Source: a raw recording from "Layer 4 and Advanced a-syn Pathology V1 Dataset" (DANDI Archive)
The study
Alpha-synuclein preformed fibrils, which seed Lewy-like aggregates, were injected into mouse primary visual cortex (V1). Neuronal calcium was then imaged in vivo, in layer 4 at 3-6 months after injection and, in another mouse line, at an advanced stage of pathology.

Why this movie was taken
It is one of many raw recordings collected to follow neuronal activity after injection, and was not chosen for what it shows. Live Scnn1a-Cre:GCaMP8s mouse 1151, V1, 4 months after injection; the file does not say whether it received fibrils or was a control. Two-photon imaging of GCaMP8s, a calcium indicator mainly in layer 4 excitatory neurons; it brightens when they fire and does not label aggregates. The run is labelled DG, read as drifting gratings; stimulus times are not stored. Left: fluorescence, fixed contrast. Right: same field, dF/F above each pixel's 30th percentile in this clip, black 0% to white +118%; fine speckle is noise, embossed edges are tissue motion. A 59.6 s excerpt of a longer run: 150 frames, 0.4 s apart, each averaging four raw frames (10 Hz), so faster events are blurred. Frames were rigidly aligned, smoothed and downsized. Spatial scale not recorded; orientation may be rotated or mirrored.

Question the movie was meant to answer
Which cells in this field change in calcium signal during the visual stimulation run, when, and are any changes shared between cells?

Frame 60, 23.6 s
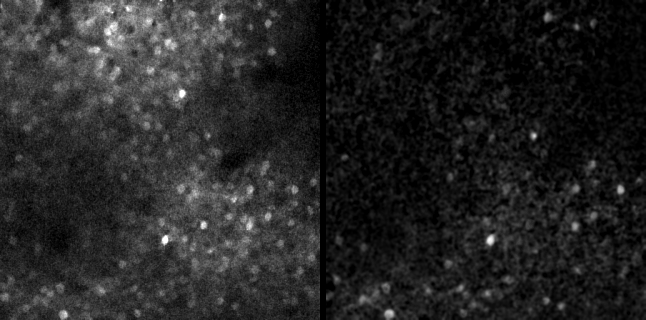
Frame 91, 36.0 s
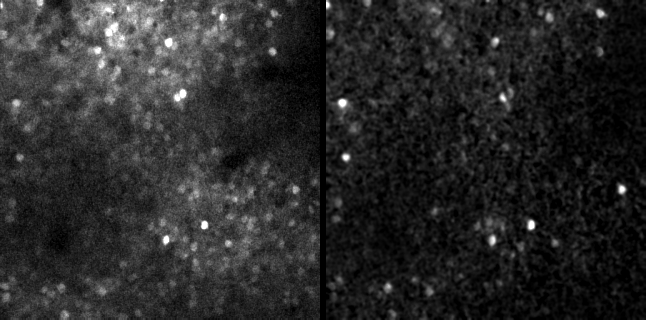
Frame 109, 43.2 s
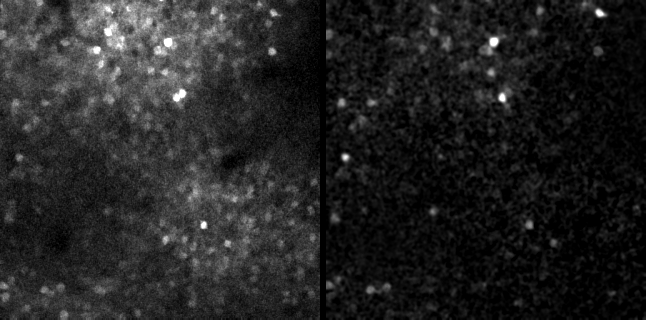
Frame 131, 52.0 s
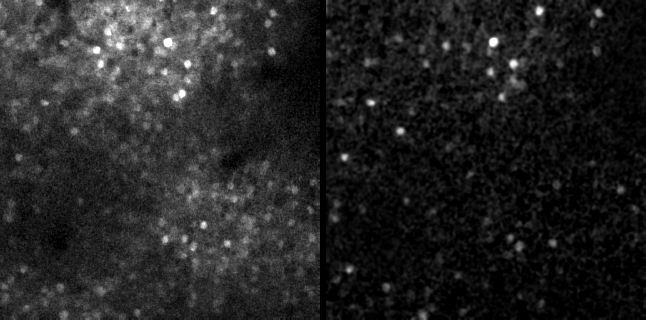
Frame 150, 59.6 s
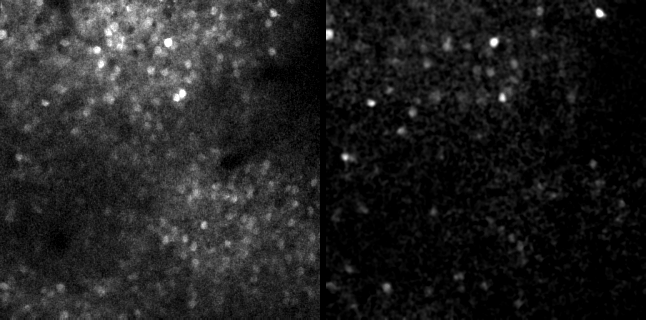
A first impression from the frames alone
Two layer 4 neurons build their calcium up cycle by cycle, as if stepping through a tuning curve. Seen: in the kymograph the lower soma rises in separate pulses at about 30.5, 34, 38, 42 and 45 s. The pulses generally strengthen to a peak near 50 s, and the signal falls sharply near 52 s. The upper soma climbs in steps near 34, 38 and 41.5 s, with notches at about 37 and 41 s. The steps match the 4 s period of the diffuse signal. The notes describe slow envelopes and a fast shared rhythm, but not a build-up across cycles. Inference: randomly ordered gratings should switch a tuned cell on and off between cycles. A graded rise over neighbouring cycles suggests an ordered sequence of directions, with the envelope tracing a tuning curve, or repeats of one stimulus with cumulative facilitation, or slow arousal gain. Residual calcium alone is unlikely to explain it, because the signal drops deeply between pulses.

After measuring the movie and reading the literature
Slow rise of visual neurons, not tuning steps
Two nerve cells in a mouse's visual cortex brightened over about 20 seconds, and one of them moved in roughly 4-second steps, but the other's cycle-by-cycle climb is a slow rise like those of many cells in this field, with no sign that it traces a tuning curve.

Two layer 4 neurons in the dense upper patch were said to build their calcium signal cycle by cycle on a 4-s beat, as if gratings were stepping through their tuning curves. What cannot be tested comes first: grating order is not stored, the clip covers 60 of 150 s, and no pupil or running record exists. The tuning-curve claim therefore has no direct test, and the indirect ones mostly go against it.

Both cells rise slowly (2 of 2). The lower soma's neuropil-subtracted mean per 4-s cycle climbs 13, 23, 36, 40, 56, 77, 91 and drops to 33, noise 2.5. One of two steps near 4 s: the upper soma's unclipped rim peaks almost every 4 s from 36 to 55 s, while its flat white top is clipping. The lower soma's peaks are irregular, without excess 4-s power. Its cycle-locked response has no significant trend at any of eight assumed phases, though seven cycles give little power; its irregular swings do grow. Troughs rise with peaks, so the cell does not fall deeply between pulses.

The 4-s rhythm is credible: 57 of 206 cells carry it, against 11-13 at control periods. Its phase from recording start agrees in 4 of 6 movies and disagrees in 2, which suggests, without proving, a stimulus clock.

The slow part is widespread: 70 of 206 cells rise and 45 fall. In slow noise with 8-20 s memory, 3-8% of cells show six consecutive rising cycles, so one selected cell is not remarkable. The changes are partly shared, however, and in the targets' patch 19 cells rise and 2 fall. That weakens a purely cell-specific account and leaves slight axial drift possible, although inactive texture and position are stable.

Ordered 30- or 45-degree directions predict returning patterns at opposite directions; those lags are near zero or negative. Slightly greater similarity of adjacent cycles in 3 of 6 movies is the one hint of order, uncorrected and absent in the other three. Averaging to 0.4 s cannot create a 20-s ramp, but the percentile baseline sharpens its look.

The best-supported account, about 60%, is slow activity or gain change over a separate 4-s modulation. Slow changes of either sign in cortical neurons, largely arousal-driven, are known (PMC6458908), and ultraslow calcium signals without sequences have been seen in visual cortex (PMC10781645). Nothing new beyond this instance is shown, and nothing bears on synuclein pathology, since injection status is unknown.

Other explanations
(a) Ordered directions, one per 4-s cycle, tracing tuning curves: about 10%. For: adjacent cycle-locked population patterns are slightly more similar than in shuffled order in 3 of 6 movies (main 0.01 against -0.14 to -0.01, p=0.007; other6 p=0.028; other4 p=0.04), uncorrected. Against: absent in 3 of 6 (p=0.37, 0.95, 0.98), all a check. Patterns do not return at the opposite direction: frame similarity in main is -0.04 at 16 s (45-degree steps) and -0.28 at 24 s (30-degree), nor at a 30-degree full turn (-0.24 at 48 s); cycle means give -0.65 at a 45-degree full turn, 32 s. Steps of 15 degrees or less are not excluded.
(b) Blocks of one repeated stimulus with facilitation or slow gain: about 12%. For: cells stay up for several cycles and the lower cell's irregular swings grow. Against: no growth in the locked part at any of 8 phases.
(c) Slow focus drift or tilt: about 12%, raised after rechecking. For: 19 up and 2 down in the upper patch, diffuse brightening there and dimming lower right. Against: inactive texture correlates 0.93-0.96 with the first block and shifts are at most 0.4 px; 90 of 115 changing cells have an opposite mover within 40 px, though that radius is generous; the lower cell falls after 51-52 s while the upper stays up. A small axial drift is not ruled out.
(d) Neuropil or display: makes the upper cell's flat top and probably some 4-s structure in the lower cell's dF/F trace; does not explain the lower cell's subtracted envelope.
(e) Residual calcium alone: under 5%; a 20-s rise needs continued firing (general knowledge of GCaMP8s).
(f) Fibril pathology: cannot be assessed.
PROCESSING: averaging four raw frames (0.4 s) cannot make a 20-s ramp but hides faster pulses. The 30th-percentile baseline blackens the quiet half, exaggerating contrast. The 60-s excerpt by itself produces negative similarity at long lags and hides recurrences. No bleaching or axial correction was made.

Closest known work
Nearest: PMC6458908 (opened): slow (infraslow) rate changes of single cortical neurons, largely set by arousal, a substantial share anticorrelated with the population only on slow timescales; cites two V1 studies with cells coupled positively and negatively to arousal. Same: slow, opposite-signed changes. Differs: spiking, prefrontal, arousal treated directly. Left as new: only that this occurs in this layer 4 GCaMP8s clip, with cause unknown.
PMC10781645 (opened): minute-scale entorhinal sequences; in visual cortex some cells were ultraslow and periodic without sequences, possibly following running speed. Differs: darkness, wheel, long sessions.
PMC4534383 (opened): V1 variability as shared multiplicative gain plus additive offset. Differs: trial-based population recordings.
PMC7092962 (opened): most mouse layer 4 neurons respond to gratings, bandwidth about 43 degrees. Differs: 16 directions, 6.5 s with 13-s blanks.
PMC6971207 (opened): Scnn1a layer 4 neurons respond less to a grating made familiar over days; different timescale.
PMC9186107 (opened): arousal-linked slow drift in monkey V4 over many minutes.
PMC8643497 (opened, a check, no match for grating or orientation terms): cortical alpha-synuclein circuit study, not this data.

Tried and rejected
Recurrence at 30- or 45-degree steps: none. A late rebound in population similarity looked like a 70-s cycle, but slow noise gives the same shape. My first report said rising and falling cells are interleaved in the dense patch; with cleaner selection it is 19 up, 2 down there, so this is withdrawn. The earlier cell detection used local background subtraction, which can invert the surround of bright cells; a check avoids it. In a check the upper soma was excluded as saturated, so its steps rest on rim pixels only. Brightening onsets cluster mod 4 s in main (0.33 against 0.08-0.17, n=145 cells); other3 clusters at another phase, other4, other2 and other5 little. Phases printed in a check had a sign error; a check is correct. Recovering grating order: impossible.

